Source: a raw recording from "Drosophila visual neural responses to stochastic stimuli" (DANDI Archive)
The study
The authors alter ion channel expression in single cell types of the fly motion-detection circuit and ask how the timing of excitatory and inhibitory inputs relates to the speed tuning of motion detection. Mi1 cells are excitatory medulla inputs to the direction-selective T4 cells.

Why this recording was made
It is one of many, from flies with and without channel manipulations, and was not chosen for what it shows, so it may be uneventful. This is a female control fly with no manipulation listed (Mi1_GC6f). Mi1 neurons in the optic lobe of the living fly express GCaMP6f (brighter when calcium rises), imaged by two-photon microscopy at 930 nm. One greyscale fluorescence panel. The clip covers 0 to 59.69 s of a longer session, 195 frames, each an average of 4 raw frames (about 0.31 s apart, assuming 13 Hz; the series header says 3 Hz, taken to be an error). Averaging blurs fast changes. The session used visual stimuli, but what was shown during the clip and when is not stored. Stripes or uniform flicker are probably stray stimulus light. Frames appear already motion-corrected, which can leave black margins and jumps; bleaching is not corrected. Lightly smoothed, fixed contrast, enlarged 2x; scale not recorded; the picture may be rotated or mirrored.

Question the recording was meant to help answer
How does calcium in Mi1 neurons change over time in a control fly during a visual-stimulus session?

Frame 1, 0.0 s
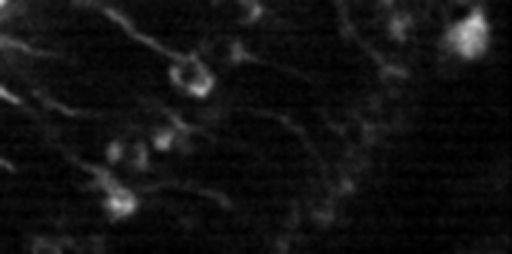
Mi1 neurons are columnar cells of the fly's medulla, roughly one per point in visual space. From other work, each has a cell body in the rind outside the neuropil and sends in a single fibre that branches in layers M1, M5 and M9–M10. L1 releases glutamate, which inhibits Mi1 through chloride channels; GABA receptors also help make the pathway ON-selective [PMC6845231]. Light increments silence L1, so Mi1 depolarizes in a graded way, calcium enters through voltage-gated channels, and acetylcholine release excites T4 dendrites in M10. Ion channels help set how fast this signal rises and decays, so this unmanipulated fly provides a baseline for Mi1 timing.

Here the plane passes through the cell-body rind and probably the outer edge of the neuropil. Several somata appear as rings, because GCaMP6f fills the cytoplasm but is largely excluded from the nucleus, and thin neurites run between them, one joining the clearest ring. The faint, patchy band farther along is probably a row of arbors. One large body in the close-up is bright throughout, without a dark nucleus. It lies beyond the band, on the far side from most somata, so it may be a dense arbor deeper in the neuropil; a soma cut off-centre or an unhealthy, calcium-loaded cell is also possible.

Brightness mixes indicator amount with calcium, so one frame cannot tell whether any cell is active. Somata may also report only weak, slow versions of the signals in the arbors.

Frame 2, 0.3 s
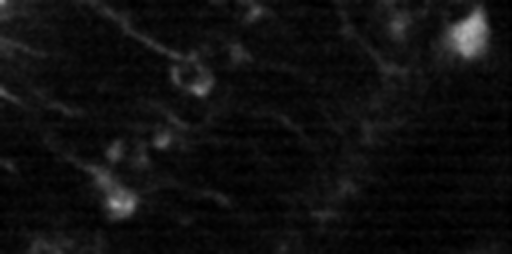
Many Mi1 cells dim together within about 0.3 s: the clearest ring-shaped soma loses about a third of its signal, the smaller somata below it a quarter to two-fifths, and most neurites fade too. The soma with a thick neurite stump fades less, by about a sixth, and the large, uniformly bright body barely changes. A simple drop in laser power should dim every structure by the same fraction, so this unevenness argues against it.

One reading is falling calcium: Mi1 repolarizes, its calcium channels close, and pumps and buffers clear calcium from thin neurites faster than from somata. But that signal should be at least as large in the arbors as in the somata, and the patchy band fades no more than the somata do. A slight movement of the brain along the optical axis could dim thin neurites and ring walls selectively. GCaMP6f can also lose brightness as scanning begins. One step cannot separate these; a later rebound would favour calcium or focus over lasting bleaching.

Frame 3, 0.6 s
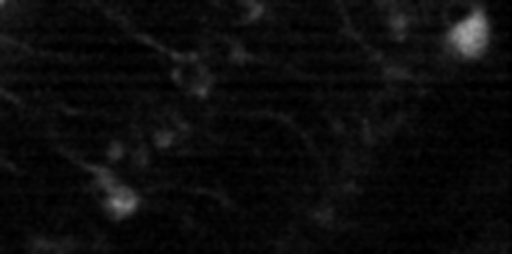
The Mi1 somata and neurites dim further, and still all together. The ring-shaped soma is down to about 40% of its starting signal and the small somata to about 40–50%, the stumped soma keeps two-thirds, and even the large body has now lost about a sixth. No structure brightens as these fade: the fine arc in the middle of the field is no longer than before, and its far stretch is fainter. A brain moving in depth to expose other cells should bring something new into view, so a swap of cells is not seen here, although the plane could have moved off most of these structures at once.

Falling calcium is not an easy fit either. Mi1's calcium signal should be at least as strong in its arbors as in its cell bodies, yet the patches of the band lose only about 30–45% while the ring-shaped soma loses about 60%. Mechanical movement therefore remains the likelier cause, but neither is shown. One soma near the large body has been fading since the start, so far in step with the rest.

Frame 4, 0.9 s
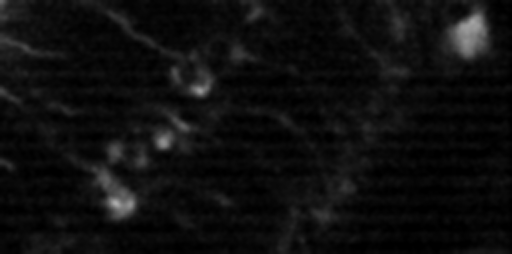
The Mi1 cells recover much of their signal within about 0.3 s, again nearly all together. The ring-shaped soma regains the bright cytoplasm on one side of its nucleus, the small soma below it more than doubles beside a newly visible stretch of neurite, the stumped soma returns almost to its starting level, and the mid-field arc and the thin process near the stumped soma also gain signal. The rebound rules out lasting bleaching as the main cause of the earlier dimming. Because the same structures return in the same places, it looks like one shared cycle and not one set of fibres replacing another. Tissue moving back toward the focal plane and a shared rise in calcium both remain possible.

The soma near the large body behaves differently: it keeps fading while its neighbours recover. A cell that declines on its own schedule, indifferent to the shared cycle, is a better candidate for calcium being cleared after earlier activity, although three or four time points are few to judge by.

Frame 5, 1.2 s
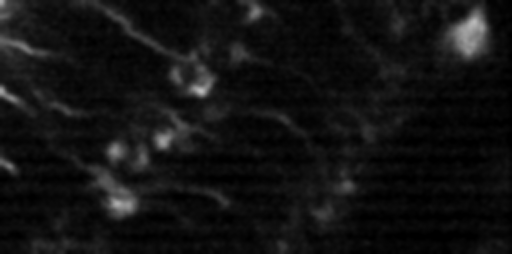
The Mi1 neurites brighten again and complete one shared cycle about 1.2 s after the first bright frame. Several roughly parallel fibres on the side toward which the ring-shaped soma sends its neurite about double together, most strongly where they leave the field, and the small soma nearest them also brightens. The curved process near the stumped soma and the mid-field arc rise with them. The stumped soma and the large body change little, so cells take part to different degrees, but none moves in the opposite direction. That fits one rhythmic influence on the whole field, probably mechanical; a shared calcium rise is not excluded.

The soma near the large body and the end of the patchy band beside it take no part in the recovery; that soma is now at about half its starting signal. This slower, local decline probably reports falling calcium in one cell.

The mid-field arc and the neurite of a small triangular soma next to the ring can both be followed toward the patchy band, which supports the band as a row of Mi1 arbors at the neuropil edge. The ring-shaped soma's own fibre leads the other way.

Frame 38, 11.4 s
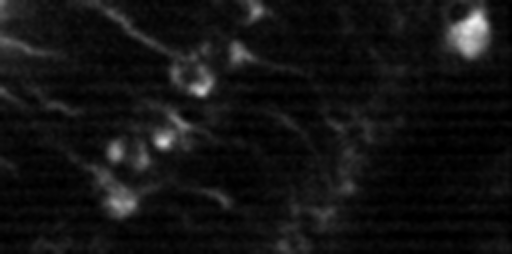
Two kinds of change now separate in the Mi1 cells. One is the shared cycle, which repeats about every 1.1–1.2 s: the ring-shaped soma and the small somata below it brighten at 10.5 s, fade through 11.1 s and recover by 11.4 s, while the stumped soma changes much less. Successive cycles return to similar peaks in the same places, with no lasting loss of indicator.

The other is slow and belongs to single cells. The soma near the large body, dim at about 4 s, rises more than twofold to a peak near 7 s and is back down by about 10.5 s, almost untouched by the shared cycle. The soma at the field's edge does the reverse: it more than triples within one frame at 3.4 s and has fallen back by 4.0 s. Transients with different timing in different cells are what calcium in Mi1 neurons viewing separate points should look like, although a small change in depth could also favour one soma over another.

The bright moments at 10.5 and 11.4 s do not favour the same structures: the edge soma and parallel neurites are stronger at the first, the triangular soma and its neurite at the second. This also points to cell-by-cell signals riding on the shared rhythm.

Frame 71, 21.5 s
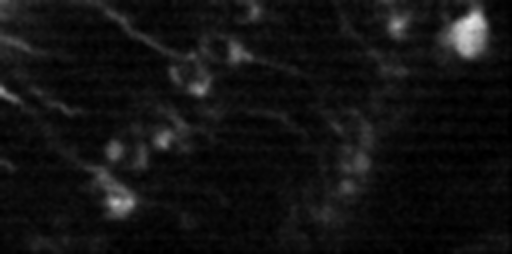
One column of the medulla lights up at 12.6 s, probably a calcium rise in a single Mi1 neuron. A compact cluster of arbor patches in the upper part of the band more than doubles within about 0.3 s, together with the dim flank of the large body and a faint soma beside the one at the field's edge, and all fall back over about 2 s. The cluster keeps the same pattern of patches while its brightness changes, which fits indicator brightening in place better than new tissue entering the plane.

Other cells follow their own time courses. The large body gains about 70% by 14 s and returns by 20 s, together with the triangular soma, its neurite and the patch of band that neurite reaches. From about 20 s the soma near the large body brightens steadily and is roughly threefold up by 21.5 s, through a phase in which most somata are at their dimmest. Two of the small somata lose most of their rhythm and fade from 16 to 20 s, then recover; depth or calcium could explain that.

The shared cycle continues: the ring-shaped soma and small somata fade until 20.9 s and recover within about 0.3 s. The triangular soma now looks like the bright cytoplasm on one side of a faint ring, probably a cell with its nucleus in the plane.

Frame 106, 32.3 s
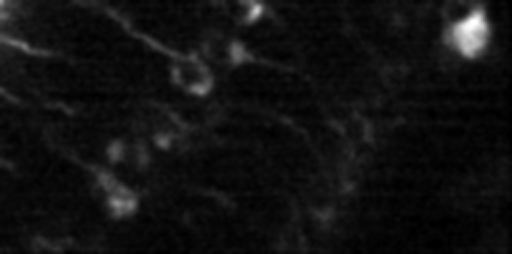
Calcium probably falls in one Mi1 cell and rises in others during these ten seconds. The soma near the large body peaks at about 22.5 s, five times its resting signal, then declines over some 5 s and is nearly invisible by 28 s. So slow and smooth a decline, with almost none of the shared rhythm, suits calcium being cleared from a cell body. The soma at the field's edge is dim until about 26 s, then brightens repeatedly and reaches about five times its earlier level at 29.8 s. Near 29 s the far end of the patchy band also doubles, along with the mid-field arc that leads to it and a faint, deeper patch beyond the band, which may be a second arbor layer of the same columns.

The ring-shaped soma and stumped soma keep their places and usual range meanwhile. A change in depth could still contribute, since the soma near the large body and the edge soma tend to alternate.

The shared cycle goes on. At 32.0 s the ring, small somata, stumped soma, curved process and parallel neurites all brighten together, then most fade within about 0.3 s, while the large body stays bright, so changing illumination alone fits poorly.

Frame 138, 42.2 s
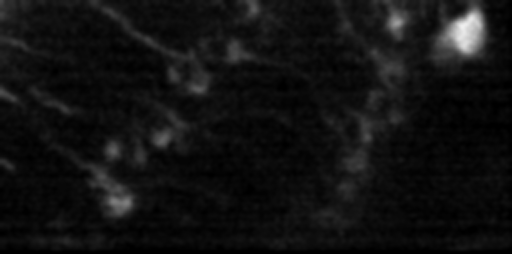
Several Mi1 columns now become active in turn, ending with a rise along much of the patchy band. At 35.4 s the triangular soma and the large body peak together, the soma at more than twice its usual level, with the neurite and band patch that belong to that soma. The large body may therefore include deeper arbors of the same column, perhaps in M5, and need not be a soma.

From 40.6 s the middle of the band roughly doubles, the soma near the large body climbs fivefold from its resting signal, and the arbor cluster and flank that lit at 12.6 s brighten again by 41.8 s. Different columns rising within about a second of each other could share a visual stimulus or a change in the fly's state. The image also shifts slightly in these frames, so a small movement of the brain may add to the rise, but the patches of the arbor cluster keep the same pattern as before.

The triangular soma's neurite can be followed in a curve toward the band at 40.9 s, while the ring-shaped soma's fibre still leads the other way. At 41.2 s the ring nearly vanishes while the band persists; most structures peak at 41.8 s and then begin to fade with the shared cycle.

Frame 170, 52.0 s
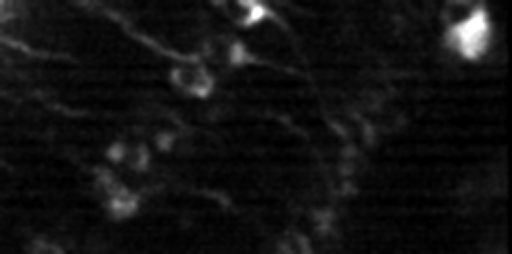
The wave of Mi1 activity subsides and a different set of cells then rises. The soma near the large body reaches its highest level at about 43 s and declines to rest by 47.5 s, the band is back to its usual level by about 44 s, and the large body falls to its dimmest, less than half its 41.8 s signal, near 47 s. Calcium being cleared from several cells fits this, though a change in depth could add to it, because the ring-shaped soma and stumped soma keep cycling in their usual range.

From 48 s the far end of the band brightens for about 4 s. After 50.5 s the soma at the field's edge, the triangular soma and the large body rise together: the edge soma more than doubles between 50.5 and 50.8 s and is about three times brighter by 52.0 s, and the large body gains about 80% between 50.2 and 52.0 s. The edge soma stays intensely bright even as the small somata dip at 51.4 s and recover, so its signal is not simply the shared rhythm.

Its fibre, the triangular soma's neurite and the mid-field arc all bend toward the band, which supports the band as a row of Mi1 arbors at the neuropil edge.

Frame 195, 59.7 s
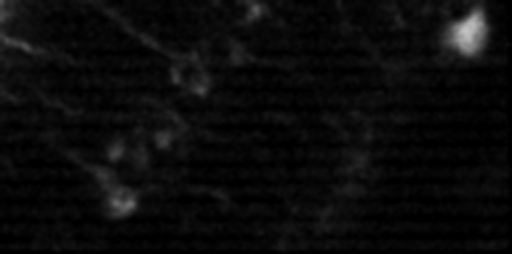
A single medulla column gives the clearest calcium signal of the clip. Between 52.6 and 52.9 s its compact cluster of arbor patches doubles in brightness, holds a plateau until about 55 s and is back at rest by 57.8 s. The faint soma beside the edge soma rises and falls with it, as does the thin curved fibre running from that region to the cluster, so soma, primary neurite and arbor of probably one Mi1 cell are seen active together. The flank of the large body joins them but climbs more slowly, to about fourfold at 55.1 s; it may be that column's deeper arbor, perhaps in M5. The neighbouring part of the band does not follow, and the cluster showed the same patches faintly beforehand, which argues against a mere change in depth.

A fast rise and a sustained plateau resemble Mi1 responses to prolonged light [PMC13211874], but no stimulus record confirms a light response. The edge soma, triangular soma and large body peak near 52–53 s and decline to 59.7 s, each on its own course.

The fast shared cycle persists, with the small somata and parallel neurites peaking at 59.1 s and fading by 59.7 s. The stumped soma's fibre runs roughly parallel to the ring-shaped soma's, away from the band, so not all these cells converge there in this plane.

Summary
Mi1 neurons carry light-increment signals through the medulla: light silences L1, Mi1 is released from glutamatergic inhibition, calcium rises and acetylcholine excites T4. This circuit is known from other work. The plane here cuts Mi1 somata, their primary neurites and a patchy band that is probably their outer arbors.

Two processes overlap. The first is a shared rhythm: from 0.0 to 59.7 s nearly all somata and fibres brighten and dim together about every 1.1 s (single cycles about 0.7–1.4 s). No structure brightens as the others fade. The ring-shaped soma, small somata and parallel fibres swing more than twofold, the band less, and the large body hardly at all. The second is a set of slower transients, lasting about 1–7 s, in single cells or columns. The soma near the large body rises near 7, 22.5 and 43 s. One column's arbor cluster lights at 12.6, 41.8 and, most strongly, 52.9–57 s. The triangular soma, its neurite and its band patch rise together, for example at 35.4 s.

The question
The movie answers this in part. Calcium in Mi1 neurons probably changes cell by cell: individual cells rise several-fold over 0.3 s to a few seconds, some hold a plateau for 2–3 s, then decay, often out of step with their neighbours. The best evidence is at 52.9 s, when an arbor cluster, the fibre leading to it and a faint soma rise together, keep their pattern and leave the adjacent band unchanged. Another control fly of the series shows similar seconds-long transients differing between columns. The ring-shaped soma shows no such event, and its peaks stay in a similar range throughout, so bleaching is slight. Small depth changes may add to some transients. Stimulus times are missing, so it cannot be said which transients were visual responses, and the 0.3 s averaging and the rhythm prevent any usable value for response timing.

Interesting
1. The shared rhythm is larger in somata and their neurites than in the band, the opposite of what Mi1 calcium should do, and its period wanders, unlike a timed stimulus. It is probably mechanical, such as muscle or haemolymph pumping moving the tissue. I am confident of the rhythm, less so of its cause. Unaveraged frames and a calcium-insensitive red marker would separate these.

2. The large body may not be a soma. Its core follows the triangular soma's band patch and its flank follows the arbor cluster, while a faint patch farther along follows the band's far end. These could be deeper arbors, perhaps in M5, of the same columns. My confidence is moderate. A z-stack with neuropil and nuclear markers would test it.

3. The triangular soma's neurite and a faint soma's fibre reach separate band patches that share their time courses, so single Mi1 cells can be traced by activity alone. The fibres of the ring-shaped and stumped somata run away from the band, so they may enter the neuropil elsewhere or belong to another labelled type. Single-cell labelling would settle this.

